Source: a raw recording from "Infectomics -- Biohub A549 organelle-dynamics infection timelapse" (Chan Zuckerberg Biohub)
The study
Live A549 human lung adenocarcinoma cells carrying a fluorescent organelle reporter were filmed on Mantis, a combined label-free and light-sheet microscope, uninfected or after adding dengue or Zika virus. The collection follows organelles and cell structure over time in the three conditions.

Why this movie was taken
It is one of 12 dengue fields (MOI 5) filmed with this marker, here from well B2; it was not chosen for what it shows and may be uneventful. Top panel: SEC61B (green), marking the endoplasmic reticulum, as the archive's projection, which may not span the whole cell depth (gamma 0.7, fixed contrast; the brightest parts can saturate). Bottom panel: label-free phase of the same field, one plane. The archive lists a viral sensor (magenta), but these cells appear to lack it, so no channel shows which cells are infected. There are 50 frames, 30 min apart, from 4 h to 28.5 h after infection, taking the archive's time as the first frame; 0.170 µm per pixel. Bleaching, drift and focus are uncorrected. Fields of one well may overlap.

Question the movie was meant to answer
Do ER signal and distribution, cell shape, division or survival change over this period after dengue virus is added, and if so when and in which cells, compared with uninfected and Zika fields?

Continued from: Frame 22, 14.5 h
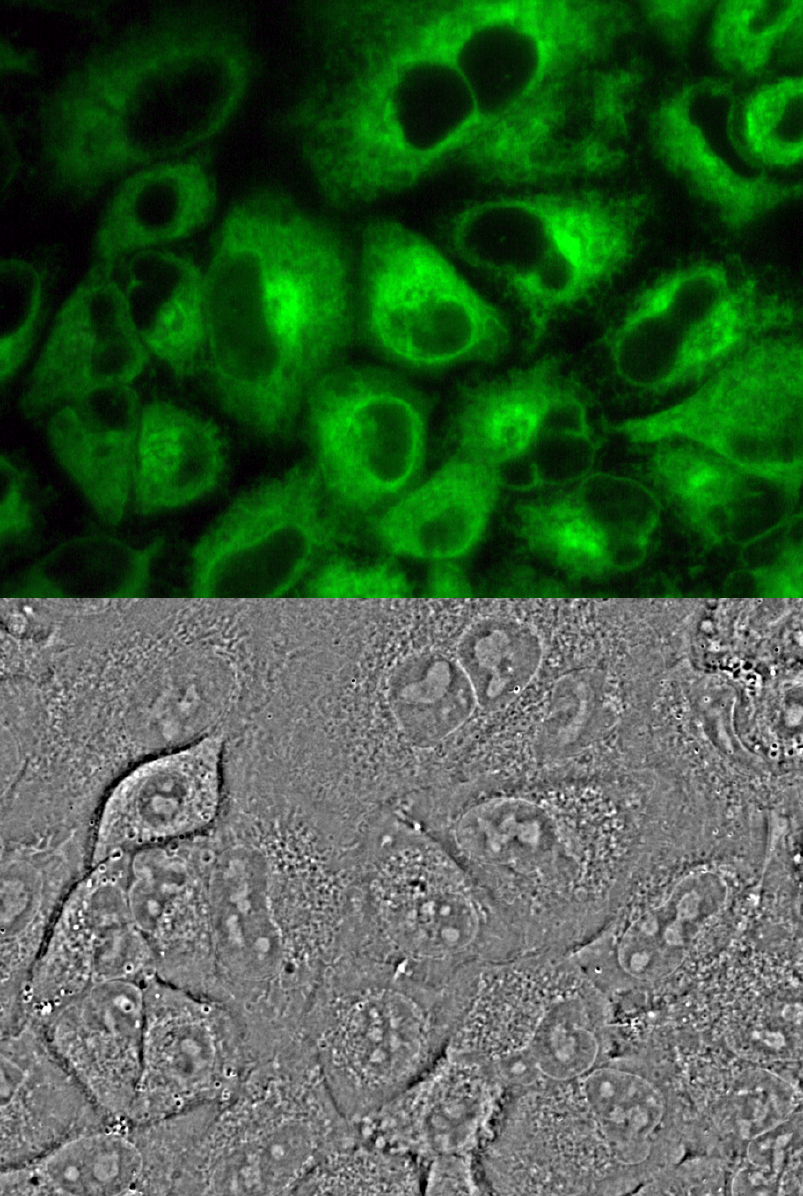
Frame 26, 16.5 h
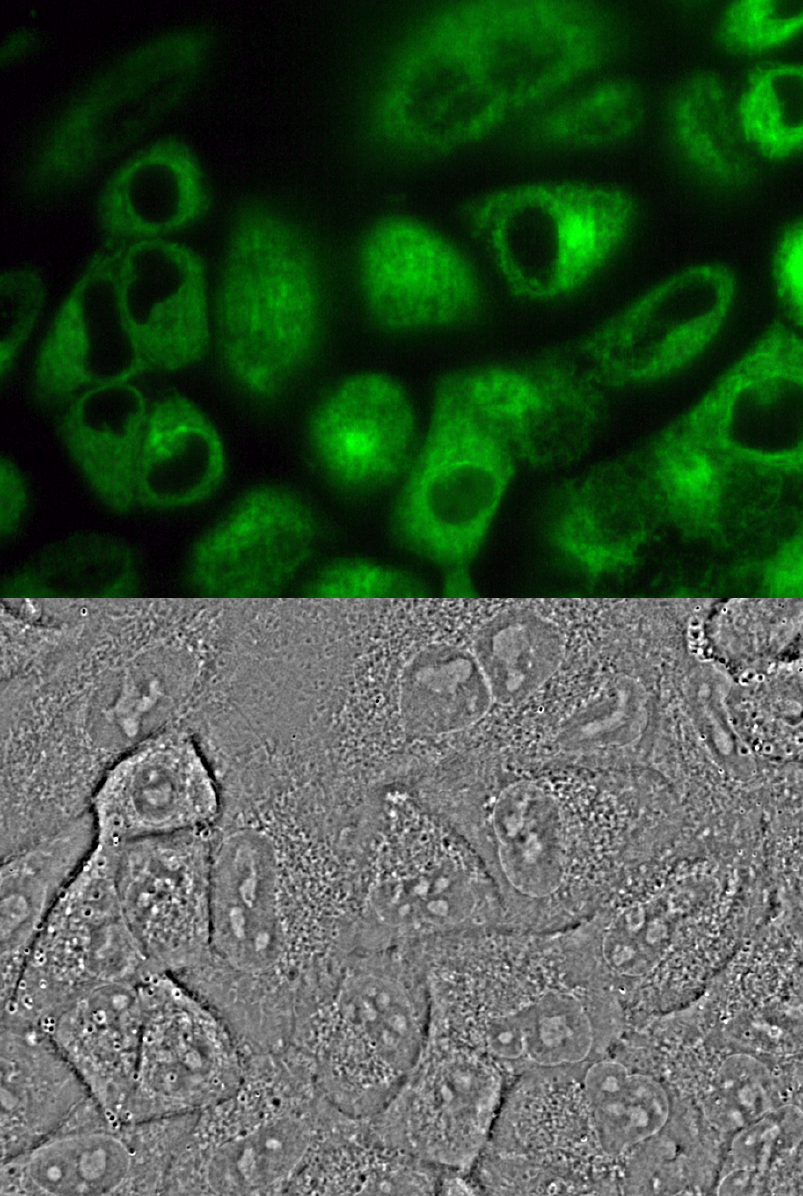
The cell with the ruffled edge below the lower central daughter was retracting temporarily, not dividing or dying. Its margin is smooth by 15.0 h, and by 16.5 h it has broadened around a single nucleus with a SEC61B rim and clear nucleoli.

In the flat cell above, the two-lobed nucleus becomes kidney-shaped by 16.0 h and a smooth oval in phase by 16.5 h. Dense ER stays against its side throughout, so the deep notch was again reversible, fitting shifting cytoskeletal load or a swelling of the nucleus itself.

Between these cells, the earlier daughter with the irregular nucleus regains a smoother main nucleus. The small compartment beside it still holds a nucleolus-like body, so a micronucleus or a narrowly joined lobe remains possible.

At 16.5 h SEC61B shrinks to hazy caps over flat cells that phase shows still spread, while the taller compact cells keep sharp rims. The focal plane has probably risen, so this is not ER loss. No new mitosis, clear death or dengue-specific ER change is visible.

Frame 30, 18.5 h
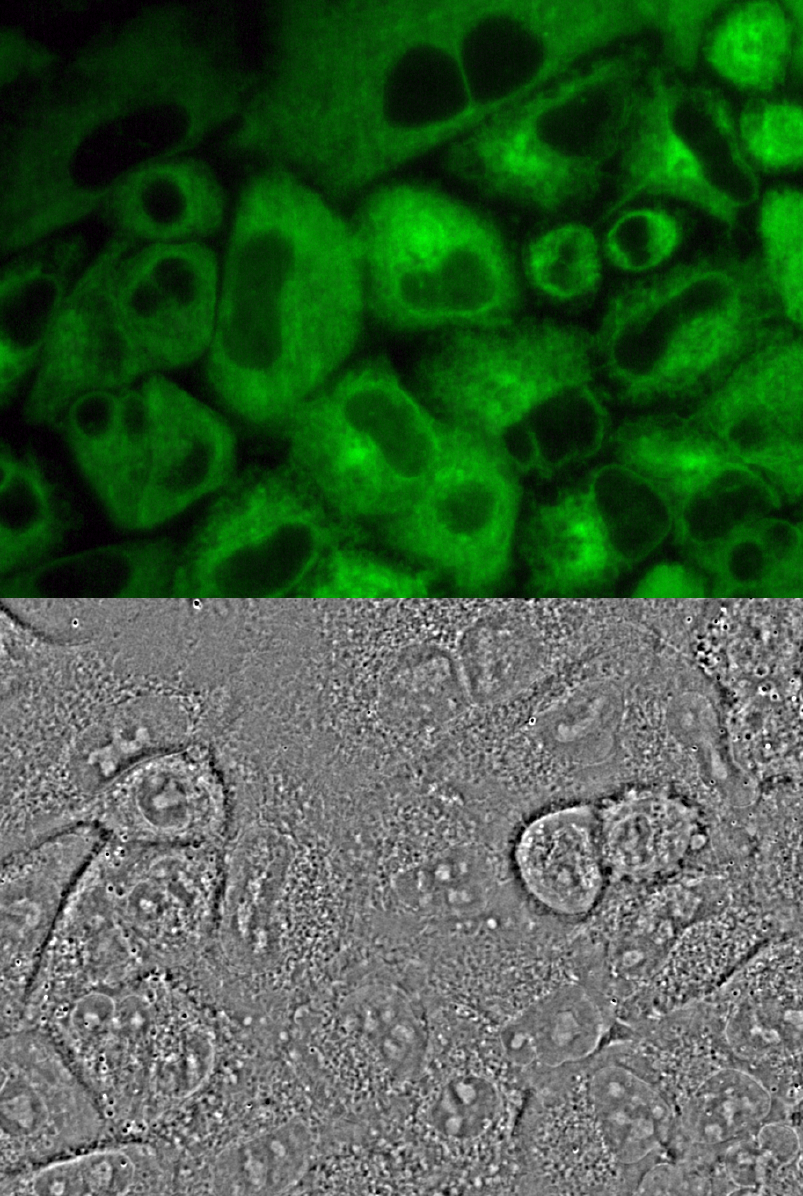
The flat cell whose nuclear notch had smoothed out has gone through mitosis. At 17.0 h its nuclear rim roughens and its nucleoli become less distinct while it is still spread, fitting prophase. By 17.5 h it is a dome, and its dense juxtanuclear ER has dispersed into curved layers around an irregular gap. At 18.0 h it is elongated with a waist, and the ER-free space runs lengthwise, consistent with anaphase chromosomes separating as the furrow forms. By 18.5 h two round daughters each enclose a small SEC61B-rimmed clearing; blebs on one probably reflect polar cortical contraction during cytokinesis. Coming just before prophase, the nuclear smoothing was probably at least partly pre-mitotic swelling.

In the earlier daughter below, a SEC61B line still separates the small compartment from the main nucleus, as it has on and off since soon after that cell's division, which favours a micronucleus over a lobe. Flat cells regain nuclear rims and peripheral ER as focus lowers, confirming that neither was lost. No clear death or dengue-specific remodelling is visible.

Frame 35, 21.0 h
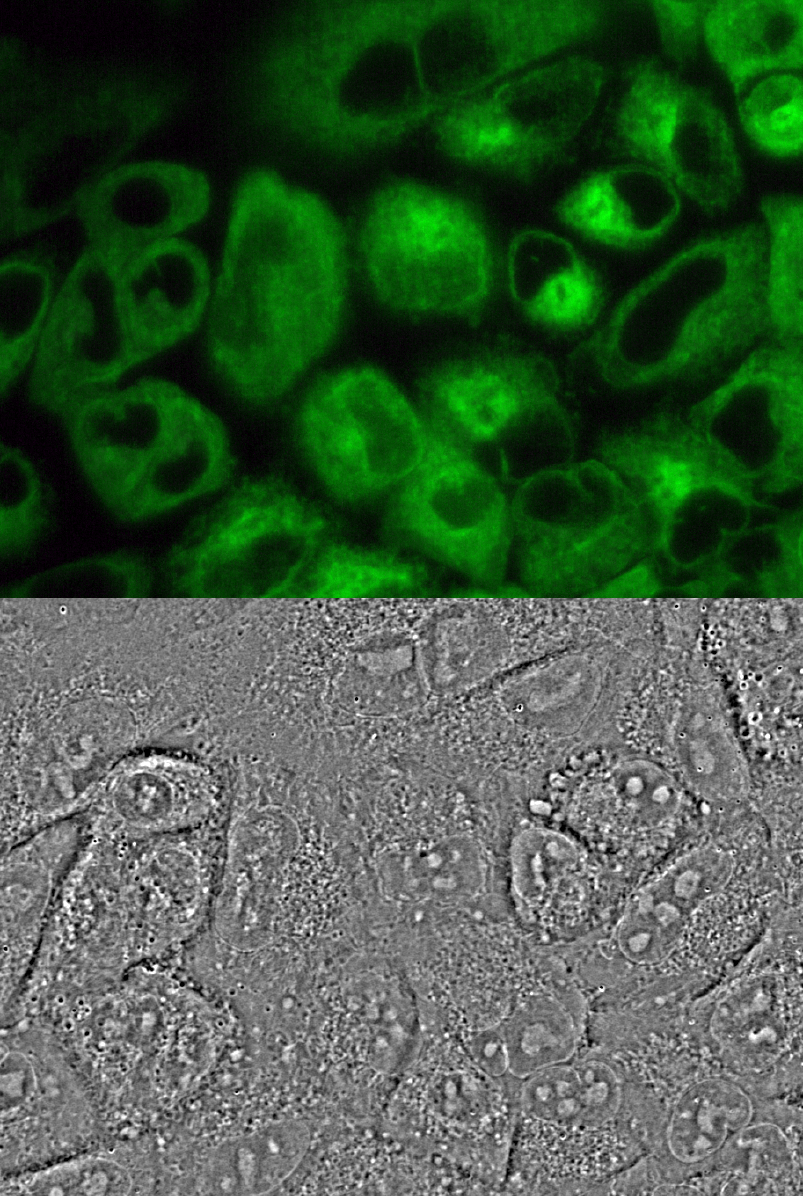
The two newest daughters have re-formed nuclei but are slow to spread. By 20.0 h each has a SEC61B-rimmed nucleus, which then enlarges, and by 21.0 h phase shows prominent nucleoli, fitting nuclear import and chromatin decondensation in early G1. Their ER has gathered into one dense mass beside each nucleus; in the upper daughter it lies toward its sister, so the earlier sister-opposed arrangement is not fixed. Both stay thick, and one still blebs 2.5 h after division, whereas the central pair flattened within about an hour. Lingering cortical contractility, weak adhesion or stress are possible; the intact nuclei argue against advanced apoptosis.

The first abrupt change in ER layout outside mitosis occurs below them. The lower daughter of the 11.0 h division has carried a dense ER patch beside its nucleus since dividing and still has it at 19.0 h. By 19.5 h that patch has about half its brightness and the ER is spread evenly through the cell, which stays flat with an intact, newly lobed nucleus. Adjacent cells keep their dense patches in the same frames, so focus does not explain it. Loss of centrosome-Golgi organisation, ER stress or infection could.

Its sister, with the probable micronucleus, keeps the ring of dense ER around a small dark centre that it has had since about 14 h, perhaps its Golgi-centrosome region. Flat cells remain spread in phase, so their shrinking SEC61B area is not ER loss.

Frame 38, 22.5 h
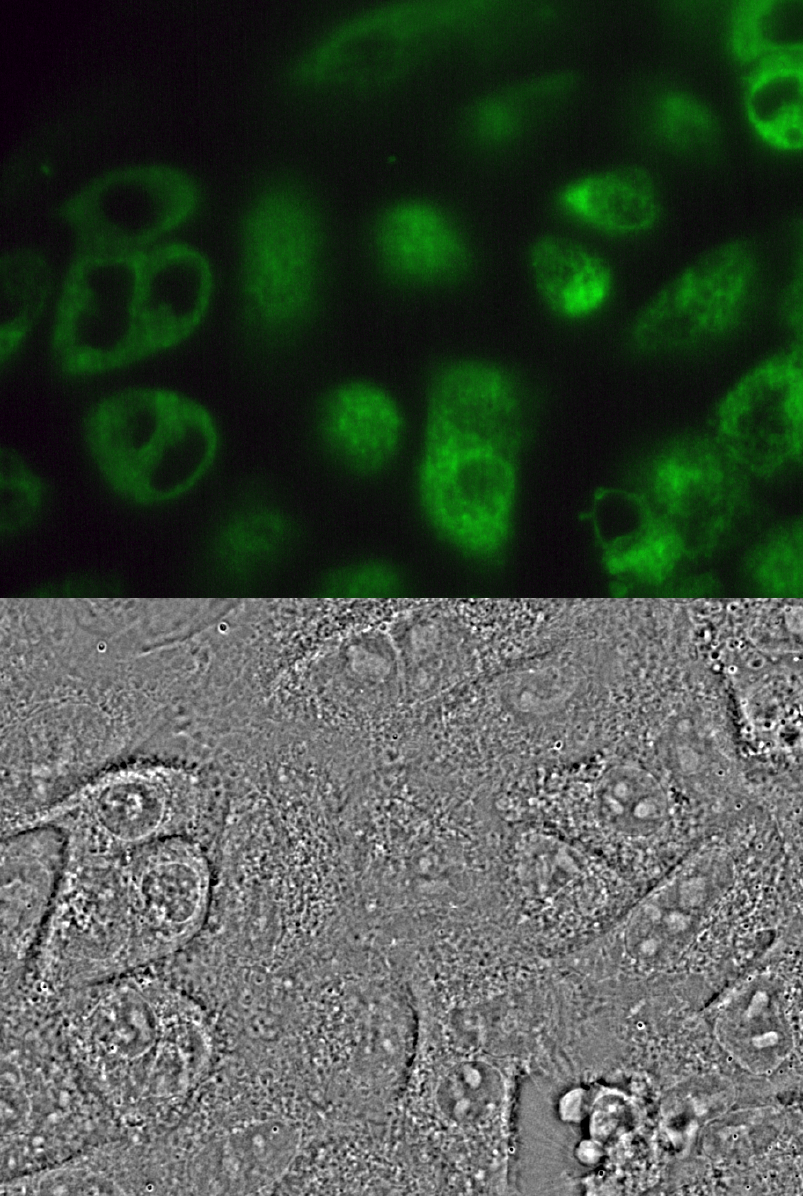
The first strong candidate for cell death is the lower daughter of the 11.0 h division, the cell whose dense ER patch dispersed at 19.5 h. It is still spread with a nucleus and nucleoli at 22.0 h, its ER still even; by 22.5 h it has collapsed into a cluster of large blebs, leaving a bare gap crossed by fine retraction fibres. Violent cortical contraction has probably torn it from most of its adhesions, as in apoptosis. SEC61B is packed to one side of a thin-rimmed dark body that overlies a rounded, clumpy structure in phase, probably the shrunken nucleus. Abnormal mitotic rounding is less likely but possible; recovery or fragmentation will decide. The ER therefore changed about 3 h before the cell's shape did, which suggests the cell was already in trouble, though one case cannot show cause. Dengue can kill A549 cells, but this cell's infection status is unknown. Its sister, with the probable micronucleus, and its other neighbour both stay spread and at 22.0 h still had dense juxtanuclear ER.

The two slow-spreading daughters have lost their blebs by 22.0 h and now flatten along a straight shared border, so their delay was reversible contractility or weak adhesion, not early death.

Elsewhere SEC61B shrinks to hazy caps over cells still spread in phase, again a focal rise rather than ER loss.

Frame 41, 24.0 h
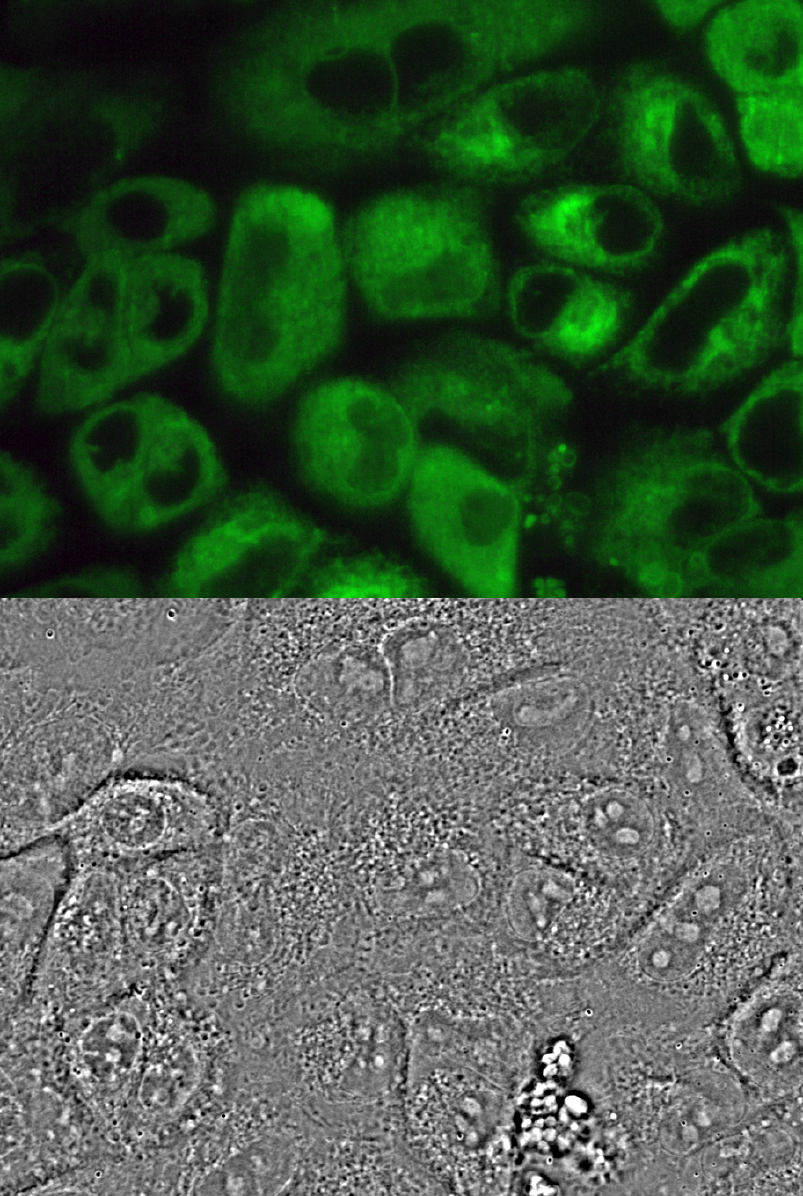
The collapsing cell has now fragmented, which makes apoptosis the best explanation and excludes recovery or mitotic rounding. By 23.0 h its large blebs have become a cluster of small, phase-bright bodies with no recognisable nucleus. Some carry SEC61B throughout and others only as a rim, so ER membrane was parcelled into the fragments. The bare gap has largely closed by the same frame, probably because neighbours spread into it. By 24.0 h the debris is a narrow column between them; crowding may be squeezing it, but no engulfment is evident. Whether dengue triggered this death cannot be told.

The change that preceded this death now appears in both flanking cells. The flat neighbour on the far side of the debris had a bright juxtanuclear patch at 22.0 h; relative to the patches of the late-spreading daughters it has about halved by 24.0 h, and its ER is diffuse. In the micronucleated sister the dense ER ring also gives way to an even haze. Focus is changing in these frames, but the late-spreading daughters keep dense ER throughout. Both flanking cells keep intact nuclei.

The tall cell beside the upper central daughter has instead gathered a compact, bright ER patch at one pole by 24.0 h.

The smooth look of the lower central daughter is mostly focus: SEC61B is granular when the plane lies near its top, blurs with the whole field at 23.5 h, and looks smoother at 24.0 h when the plane reaches its nucleus.

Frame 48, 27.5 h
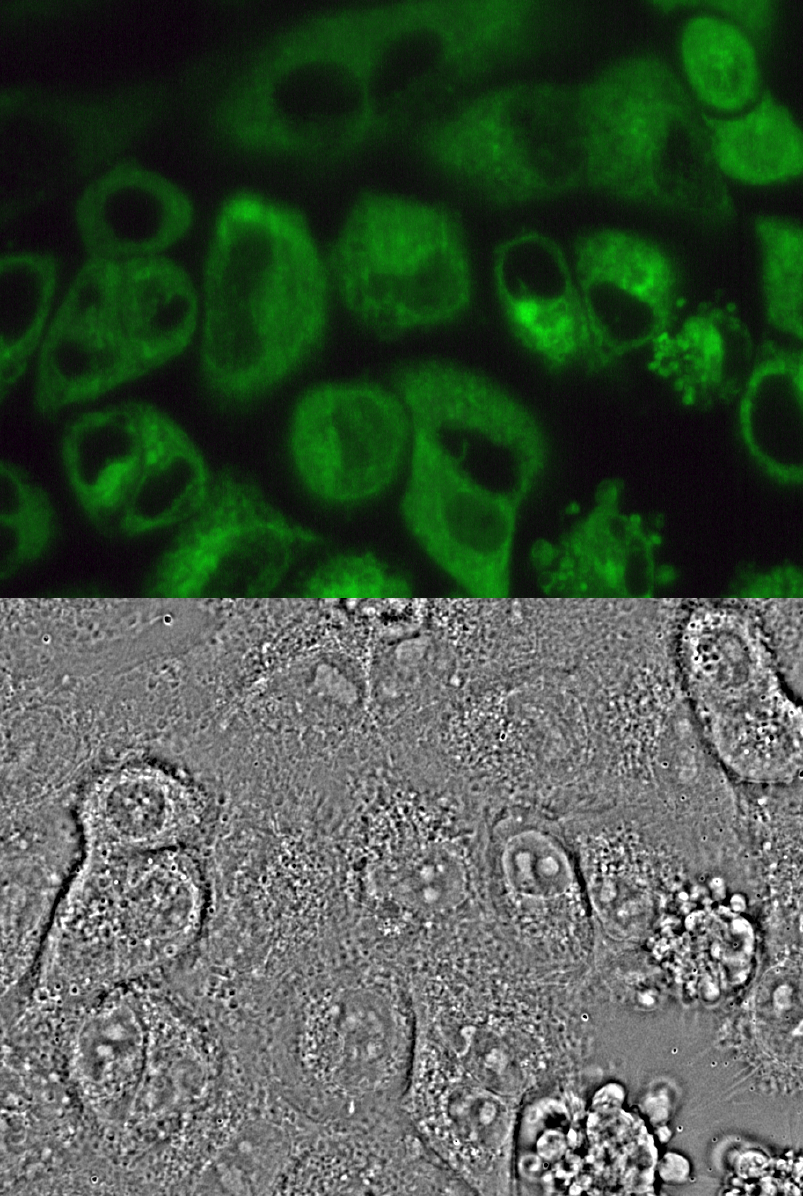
Cell death is now spreading among the flat cells around the first apoptotic one. The cell with the elongated nucleus, beside the two late-spreading daughters, is still spread at 26.5 h. By 27.0 h it has collapsed into blebs tethered by retraction fibres, with SEC61B drawn into a tight ring around a small dark centre, perhaps the shrunken nucleus. By 27.5 h it is a compact cluster. The flat cell next to the old debris is spread at 27.0 h and blebbing by 27.5 h, and a neighbour at the field edge probably collapses too, leaving an open gap.

Each detachment takes under 30 min, fitting apoptotic actomyosin contraction, though fragmentation of these cells has yet to follow. The late clustering fits dengue-induced killing, but bystander signals or local stress could also cause it.

The cell next to the debris is the one whose bright juxtanuclear ER had dispersed by 24.0 h, so as in the first death the ER lost its polarity about 3 h before collapse. The elongated cell is less clear: its dense ER dimmed, returned at 24.0–24.5 h and dimmed again by 25.0 h. Dispersal is not immediately fatal, because the micronucleated cell also has even ER and remains spread. The late-spreading daughters pivot side by side and survive with dense juxtanuclear ER.

The upper central daughter develops rounded SEC61B-free gaps around its margin, most obvious at 27.0 h; swollen vacuoles or lipid droplets are possible. The tall cell beside it keeps its polar ER patch.

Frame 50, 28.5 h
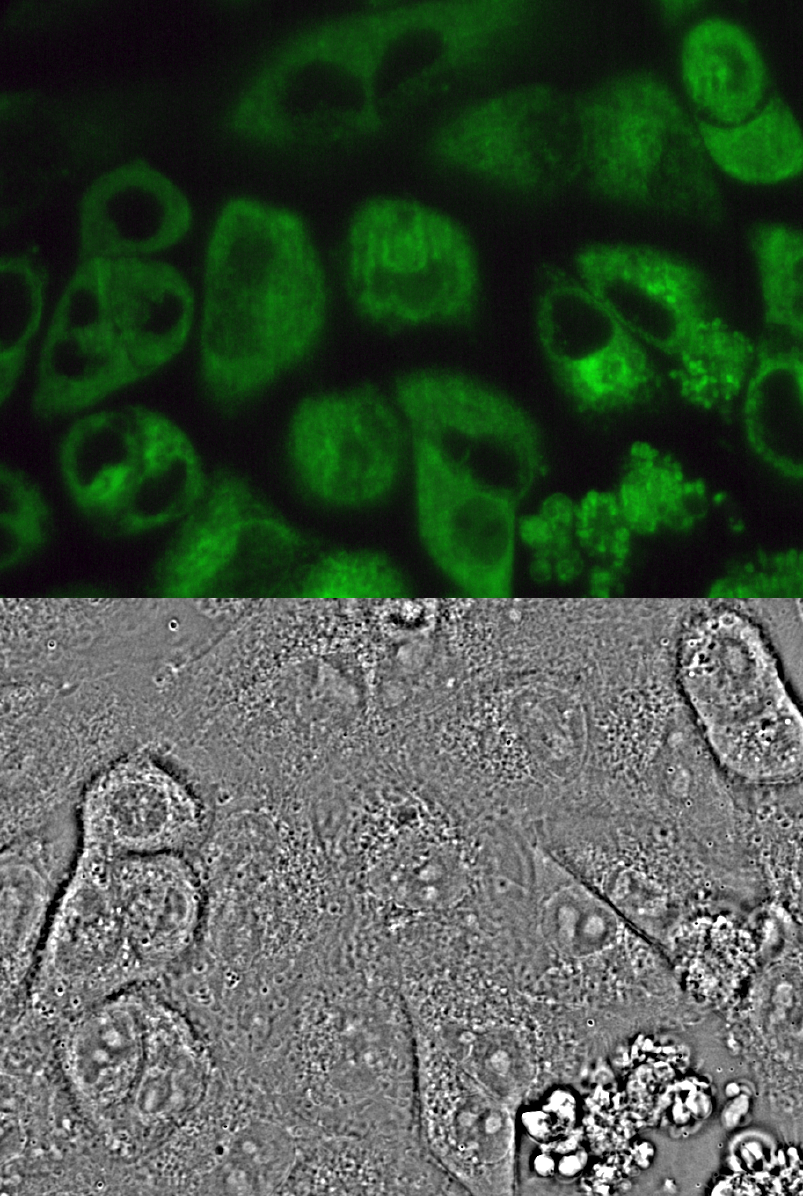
The two collapsed cells now fragment, as the first dying cell did, making apoptosis the best reading for both. The one beside the old debris goes furthest: a single blebbing mass at 27.5 h, it breaks up from 28.0 h and at 28.5 h is a chain of clusters, probably mixed with the older debris. SEC61B fills some fragments and rims others, so ER was again parcelled into them. The cell beside the late-spreading daughters loses its large blebs and dark centre and becomes a small granular mass pressed against one daughter; contact is clear, engulfment is not. The field-edge neighbour still blebs, supporting its death too.

Those daughters flatten and slide along their straight border, partly into the vacated space, with nuclei, nucleoli and dense juxtanuclear ER intact. The micronucleated cell, with evenly spread ER, also survives. The lower gap stays largely open, unlike the first, perhaps because several adjacent cells died together. In the tall cell the polar ER patch fades.

The movie therefore ends with a local late burst of death after repeated successful divisions, preceded in at least two of the dying cells by loss of dense juxtanuclear ER. In the two uninfected fields compared, no cell had fragmented by this time, whereas two other dengue fields and a Zika field also contain fragmented cells. That makes infection a more likely cause than chance, but no marker shows whether these particular cells were infected.

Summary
SEC61B sits in one continuous membrane system, so it shows the ER sheets, peripheral network and nuclear envelope together, and how mitosis and death rearrange them. Cells divided repeatedly from 5.0 h to 18.5 h, most clearly at 5.0, 11.0, 14.0 and 18.5 h. In the well-resolved divisions the cell domed, the smooth nuclear rim gave way to curved ER layers around an irregular gap, and daughters soon carried SEC61B-rimmed nuclei that swelled and regained nucleoli. Between divisions, several nuclei notched and relaxed reversibly, with dense ER filling the concave side, probably around the centrosome and Golgi. The last pair stayed thick and one member blebbed for hours, but both flattened from 22.0 h and survived. Death came late. The lower daughter of the 11.0 h division lost its dense juxtanuclear ER between 19.0 and 19.5 h, collapsed at 22.5 h and fragmented by 23.0 h. Its neighbour lost its dense ER by 24.0 h and collapsed at 27.5 h; a cell with an elongated nucleus collapsed at 27.0 h, and a field-edge cell probably followed. Apoptosis fits best.

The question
Largely answered for fields, not for single infected cells. Divisions were seen until 18.5 h and deaths from 22.5 h, clustered among flat cells beside the last daughters. In two uninfected fields, cells still divided at 22.5–26.5 h and none had fragmented by 28.5 h; two other dengue fields had deaths from 16.5 h and about 20.5 h, and a Zika field also had late deaths and late divisions. SEC61B dimmed more with dengue: in matched well-focused frames, the upper-quartile field brightness at 24–27 h was 0.64–0.70 of its 5.5–6.5 h level in three dengue fields, 0.93–0.94 in two uninfected fields and about 1.2 in the Zika field. Bleaching shared by all fields does not easily explain this, but cell loss, spreading or lower expression could. The sudden whole-field shrinkages at 7.0, 16.5 and 22.5 h occur in the uninfected fields too, so they are focus. Fields of one well are not independent, and infection was not marked in this movie's cells.

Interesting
1. Dense juxtanuclear ER dispersed about 3 h before collapse in two cells. In another field of the same well, a cell's brightest ER fell by about 40% between 13.5 and 14.0 h, 2.5 h before it collapsed. One cell here dispersed its ER and survived to the end, so this is a candidate warning sign, not a commitment to die, and it was not scored systematically in uninfected fields. Golgi and centrosome markers, an ER-stress reporter and a caspase-3/7 reporter, with dengue NS3 or dsRNA staining, would show whether infection, ER stress or early apoptosis drives it.

2. One daughter of the 11.0 h division kept a small SEC61B-rimmed compartment with a nucleolus-like body for many hours, and its sister was the first cell to die. A micronucleus from missegregated chromosomes is likely, though a joined lobe is possible. Ruptured micronuclei can recruit cGAS (PMC9894866) and so confuse readings of antiviral signalling; faulty segregation could also have harmed the sister. A DNA dye, lamin B1 and cGAS staining, with lineage tracking in infected and uninfected cells, would test this.

3. Deaths clustered near the first dying cell, while touching daughters survived. Spreading infection, bystander signals or chance could explain this; confidence is low with so few deaths. Spatial statistics across fields, infection staining, and caspase or cytokine blockade would separate these causes.

